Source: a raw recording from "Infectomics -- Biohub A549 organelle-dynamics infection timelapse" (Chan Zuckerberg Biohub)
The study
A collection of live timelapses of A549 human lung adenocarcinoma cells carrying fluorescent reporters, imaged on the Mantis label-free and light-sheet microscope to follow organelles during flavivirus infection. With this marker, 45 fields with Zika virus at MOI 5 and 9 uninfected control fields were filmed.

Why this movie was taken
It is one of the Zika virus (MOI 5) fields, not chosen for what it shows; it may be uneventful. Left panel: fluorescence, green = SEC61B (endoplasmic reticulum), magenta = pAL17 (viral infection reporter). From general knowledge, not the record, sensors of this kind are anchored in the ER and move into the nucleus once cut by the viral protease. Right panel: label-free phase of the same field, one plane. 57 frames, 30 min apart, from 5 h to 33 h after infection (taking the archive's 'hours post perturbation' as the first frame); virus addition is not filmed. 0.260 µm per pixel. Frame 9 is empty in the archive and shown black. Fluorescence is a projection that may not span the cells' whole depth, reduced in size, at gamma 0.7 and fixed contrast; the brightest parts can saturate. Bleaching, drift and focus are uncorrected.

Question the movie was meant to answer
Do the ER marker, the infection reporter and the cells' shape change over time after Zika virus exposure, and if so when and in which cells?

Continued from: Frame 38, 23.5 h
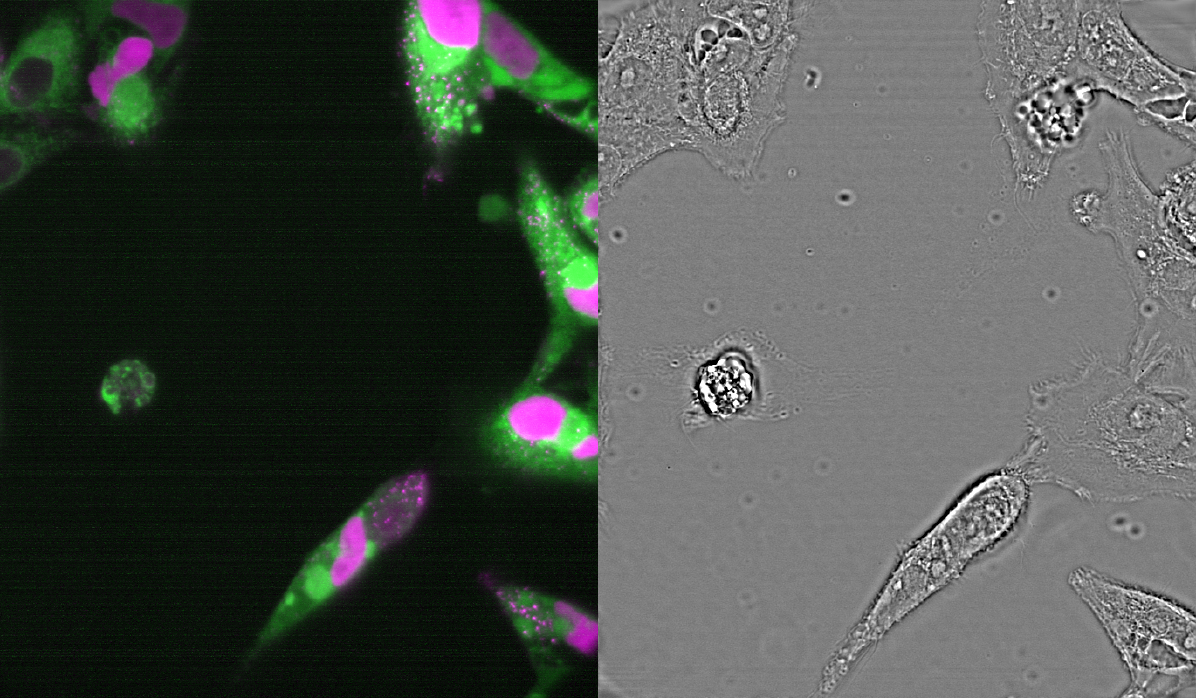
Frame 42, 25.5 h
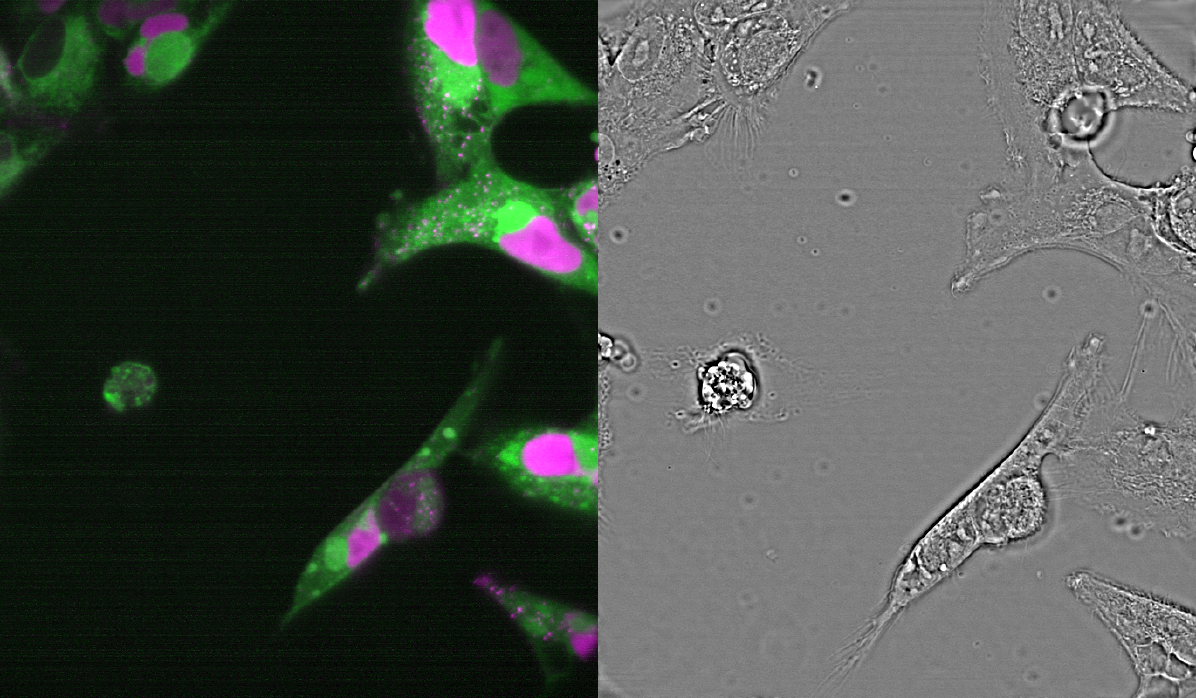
Heavily remodelled cells still migrate and make contacts. The right-edge cell whose nucleus abuts a dense SEC61B mass swings its process around by 24 h and loses its lower tail. A process from the strongly reporter-positive cell above, the one that came in beside the dead cell, touches it by 24.5 h, and the contact is broad by 25 h, with reporter puncta spread on both sides. Both cells making this contact therefore carry a bright nucleus and a compact ER mass. The right-edge cell's mass stays compact and indents its nucleus. The nearby body I called shed was more likely the process's own swollen tip.

The spindle cell extends SEC61B-containing cytoplasm past the newcomer, which by 25.5 h bulges from its side as a rounded body with diffuse reporter and no bright nucleus. Re-spreading of the newcomer now looks less likely than the spindle cell wrapping or engulfing it, though full enclosure is unproven.

The dead cell's blebs become a smooth sphere by 24 h, perhaps by swelling in secondary necrosis. The upper-left strongly positive nucleus is almost split beside its ER mass by 25.5 h.

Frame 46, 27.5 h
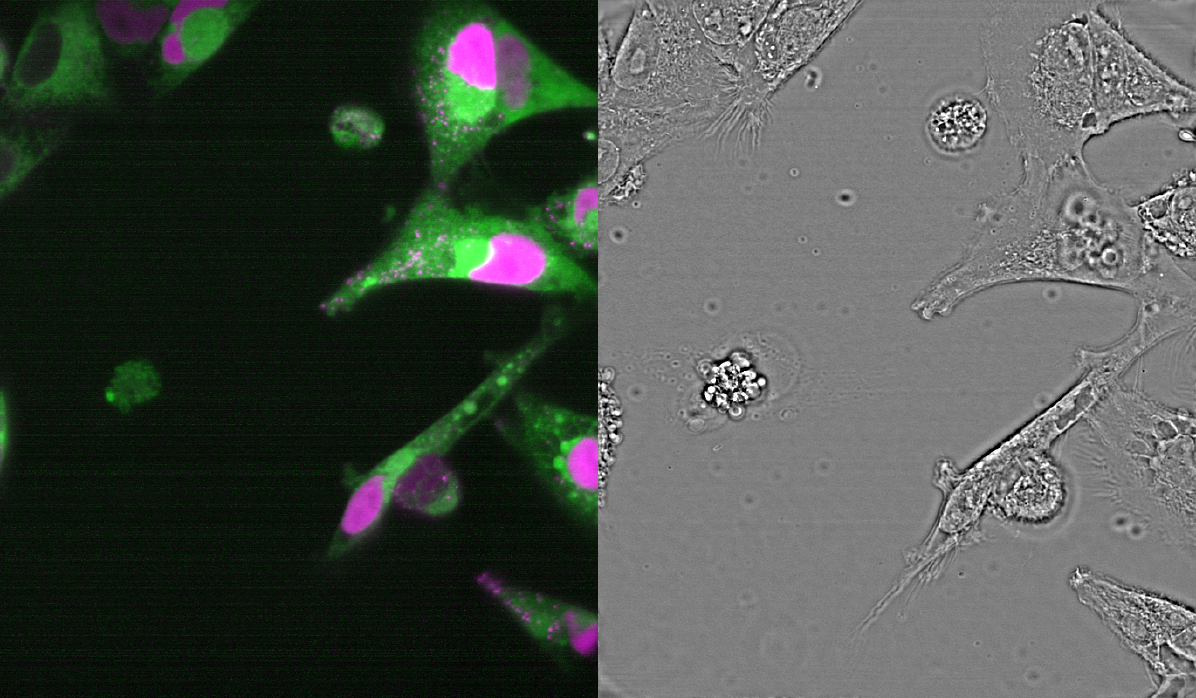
The infected-looking spindle cell repolarises around its dense ER. At 25.5 h the SEC61B globule sits on the tail side of the strongly reporter-positive nucleus; by 26 h SEC61B-dense ER lies on the opposite side, facing the process, which then lengthens until it meets the right-edge cell. The nucleus is left at the rear and smooths into an oval, so nucleus and ER mass can slide past each other within half an hour. Repolarisation of the cell probably drives this: in other cells the slower inward drift of Zika ER clusters needs neither microtubules nor actin (PMC10754076), so what moves the mass here is open.

The newcomer bulges further out, beside rather than inside the spindle cell, so my engulfment reading now looks weaker. Its SEC61B gathers into a crescent by 26 h, apart from a diffuse reporter region holding puncta; mitotic arrest or slow death remain possible.

In the right-edge cell, the ER mass cuts a deeper notch in the nucleus. The cell below it now scatters SEC61B into globules. The lone cell's corpse swells into pale blebs as SEC61B fades, fitting secondary necrosis, while a rounded, probably detached cell drifts in at 27.5 h.

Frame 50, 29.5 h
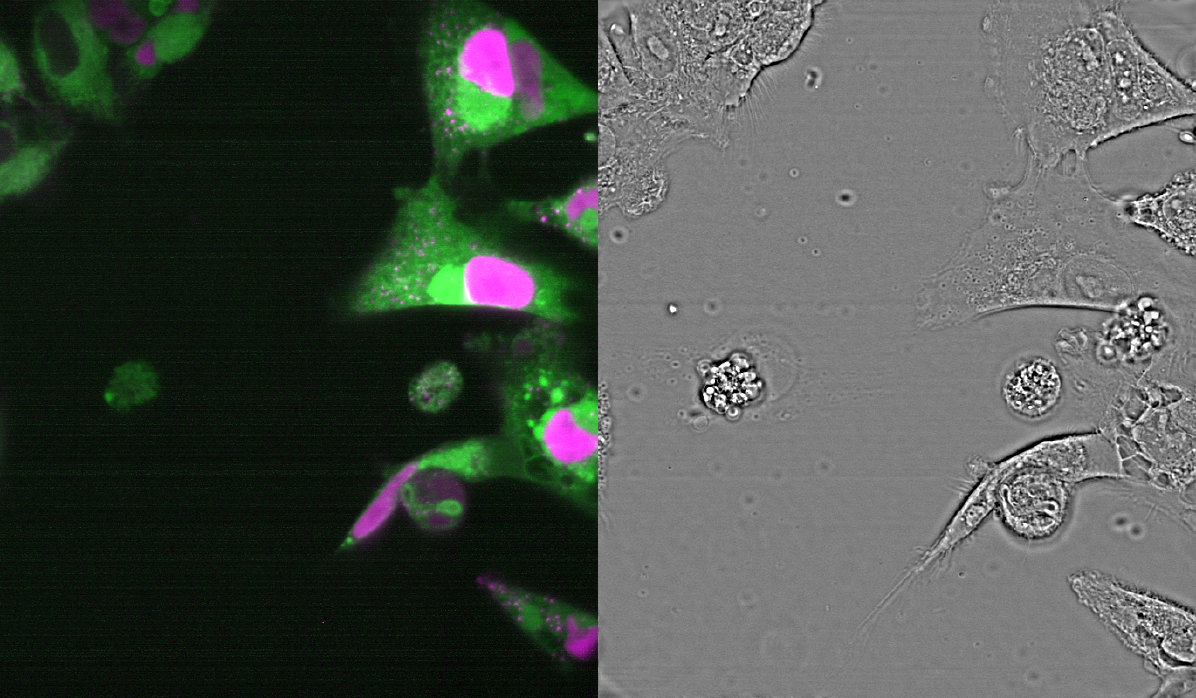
Two heavily remodelled cells reshape their fronts, while a third becomes vacuolated. The right-edge cell loses its narrow tail and spreads into a broad fan by 29.5 h. As it does, the notch in its strongly pAL17-positive nucleus flattens although the dense SEC61B mass persists, so the dent is partly reversible and probably depends on cytoskeletal tension as well as ER crowding. The spindle cell retracts its long process by 28.5 h, then builds a broad, SEC61B-poor front against the cell beside it, while its nucleus is drawn thin at the rear.

That neighbour now has large vacuoles, with SEC61B strands and globules between them. Zika is known to cause ER-derived, paraptosis-like vacuolation, but swollen endosomes could look similar.

The newcomer stays round, its SEC61B reorganising from a crescent into a ring, without division or a restored nuclear signal; slow death is favoured. The rounded floating cell settles nearby from 28 h, and refractile remains slide off the right-edge cell, which survives.

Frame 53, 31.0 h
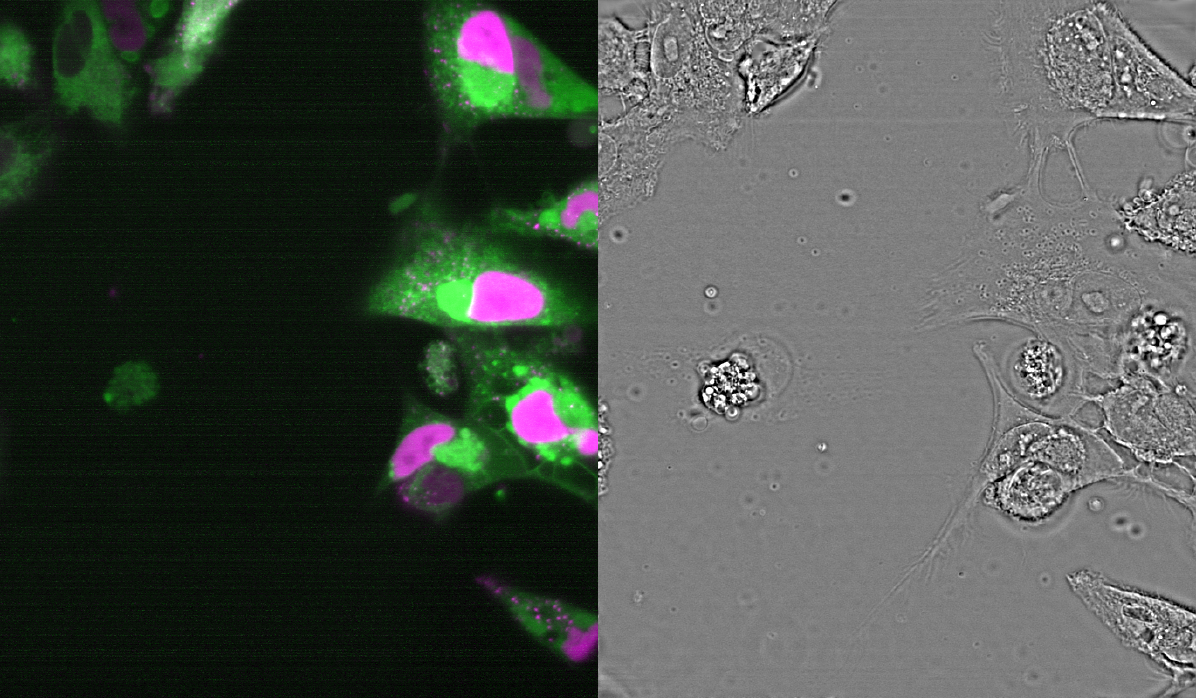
The strongly reporter-positive, ER-remodelled cell at the edge of the upper-left group dies abruptly. At 29 h it still has its notched nucleus around a dense SEC61B mass; at 29.5 h its edge pulls in, and by 30 h it has collapsed into refractile blebs holding SEC61B, with pAL17 diffuse and no bright nucleus, as if the nuclear barrier had failed. This is a second death in a cell whose nuclear distortion was followed beforehand, so virus-induced death fits. From 30 h an SEC61B-bright cell carrying reporter puncta moves in over the remains, so the two overlap at 31 h; the neighbours with dim nuclei stay attached.

The spindle cell completes its turn. Its rear releases by 30.5 h, leaving retraction fibres, and its stretched nucleus shortens, moves forward and curves around the dense SEC61B mass. This supports nuclear shape depending on cytoskeletal tension as well as ER crowding. The attached newcomer is carried along as its SEC61B ring fades, still fitting slow death.

The right-edge cell's fan narrows, drawing out a swollen-tipped tail by 30.5 h that is gone by 31 h, while its ER mass stays flat against the nucleus. The vacuolated neighbour keeps its SEC61B globules crowded around its strongly positive nucleus.

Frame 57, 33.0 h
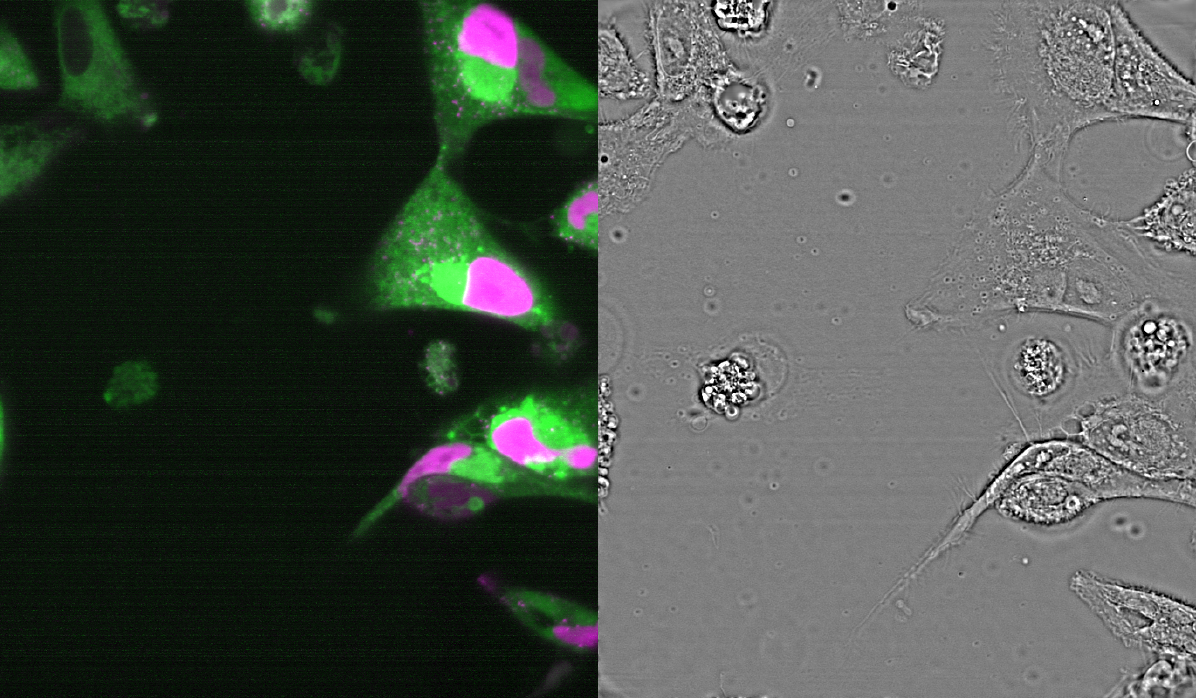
Late in infection, the surviving pAL17-positive cells still repolarise and pull on one another, while death continues in the upper-left group. The right-edge cell's fan becomes a triangle whose apex joins a process from the reporter-positive cell above by 32.5 h; its dense SEC61B mass stays flat against the nucleus. The vacuolated neighbour draws in its spread ER and packs against the spindle cell. Its nucleus, now fully in view, is two lobes joined by a thin bridge around dense ER. The spindle cell's nucleus and cytoplasm are drawn into a tail along its old retraction fibres by 33 h, again suggesting tension shapes the nucleus. The attached newcomer flattens without regaining a bright nucleus.

A moderately reporter-positive neighbour in the upper-left group collapses into blebs by 31.5 h and its nuclear signal disappears. The earlier dead cell is now a compact refractile remnant at the tip of the SEC61B-bright cell, which stays spread until 32.5 h. By 33 h that cell is gone and rounded bodies lie nearby, suggesting abrupt collapse, though it could have retracted from view. An attached neighbour with a dim nucleus still lacks dense ER, so remodelling remains selective, with infection its likeliest cause.

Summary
Zika virus translates its polyprotein at the ER, cuts it partly with its own protease, and remodels ER membrane into replication compartments. pAL17 probably reports that protease by moving into the nucleus. From 5 to 7.5 h the cells mainly migrate, with networked SEC61B and little change in nuclear reporter. Nuclear pAL17 then rises by about 30 to 70% by 10.5 h in the lowest cell, both cells of the pair and the lone spindle cell, and compact SEC61B masses follow in the pair at about 13-14 h. From 16 h, strongly positive nuclei fold, notch or become lobed around such masses, while these cells keep crawling and making contacts to 33 h. Some attached cells in the upper-left group keep dim nuclei without dense ER.

Death is scattered and abrupt. The lone spindle cell collapses into blebs at 14.5 h, after its nuclear pAL17 had risen by two thirds but without dense ER. The first cell of the pair, with a lobed nucleus and dense ER, follows at 21.5 h; its partner survives beside a strongly positive cell that came in from above. In the upper-left group, a strongly positive, ER-remodelled cell collapses by 30 h and a moderately positive one by 31.5 h.

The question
Largely answered. In the pair, nuclear pAL17 rises first (8-10.5 h) and dense ER appears about three hours later (13-14 h). Distorted nuclei follow at 16-19.5 h and are plain in several positive cells to 33 h. In two uninfected fields filmed in parallel, nuclei also carry signal at 5 h, but it falls to less than half and no comparable dense ER masses appear in the frames sampled, so infection is the likeliest cause. A second Zika field shows the same rise, masses and misshapen nuclei. Overall cell shape is a poor indicator, because cells already migrate and reshape before the reporter rises, and positive cells stay spread late.

Limits: the link is not perfect cell by cell (the lone cell rose without dense ER), many bright cells enter already positive, the brightest nuclei saturate, and no viral RNA or protein is stained.

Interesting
1. Nuclear dents are partly reversible. The spindle cell's nucleus smooths by 27.5 h and curves again by 31 h, and the right-edge cell's notch flattens by 29.5 h, while the ER masses persist. Cytoskeletal tension may act with ER crowding. Moderately sure. Test: stain dsRNA, NS3 and lamin, and inhibit myosin or depolymerise microtubules during imaging.

2. The newcomer rounds up from about 15 h, loses roughly four fifths of its reporter signal by 20 h and never visibly divides, yet remains attached to a neighbour at 33 h. Leakage in slow death, mitotic arrest, or rounding out of the imaged depth could each contribute. The state is clear, the cause is not. Test: a histone reporter with caspase and membrane-permeability dyes.

3. The surviving partner of the pair seems to stall. Its nuclear pAL17 triples from 5 to 16 h and ER globules form from 13 h, but the signal then drops by about 40% and the globules are no longer distinct by about 27 h, while the cell touching it stays saturated. It may be containing the infection, or losing reporter by bleaching and turnover, since uninfected nuclei fade too. Identity and trend sure, cause not. Test: end-point viral RNA and total reporter staining, with interferon signalling blocked in parallel.

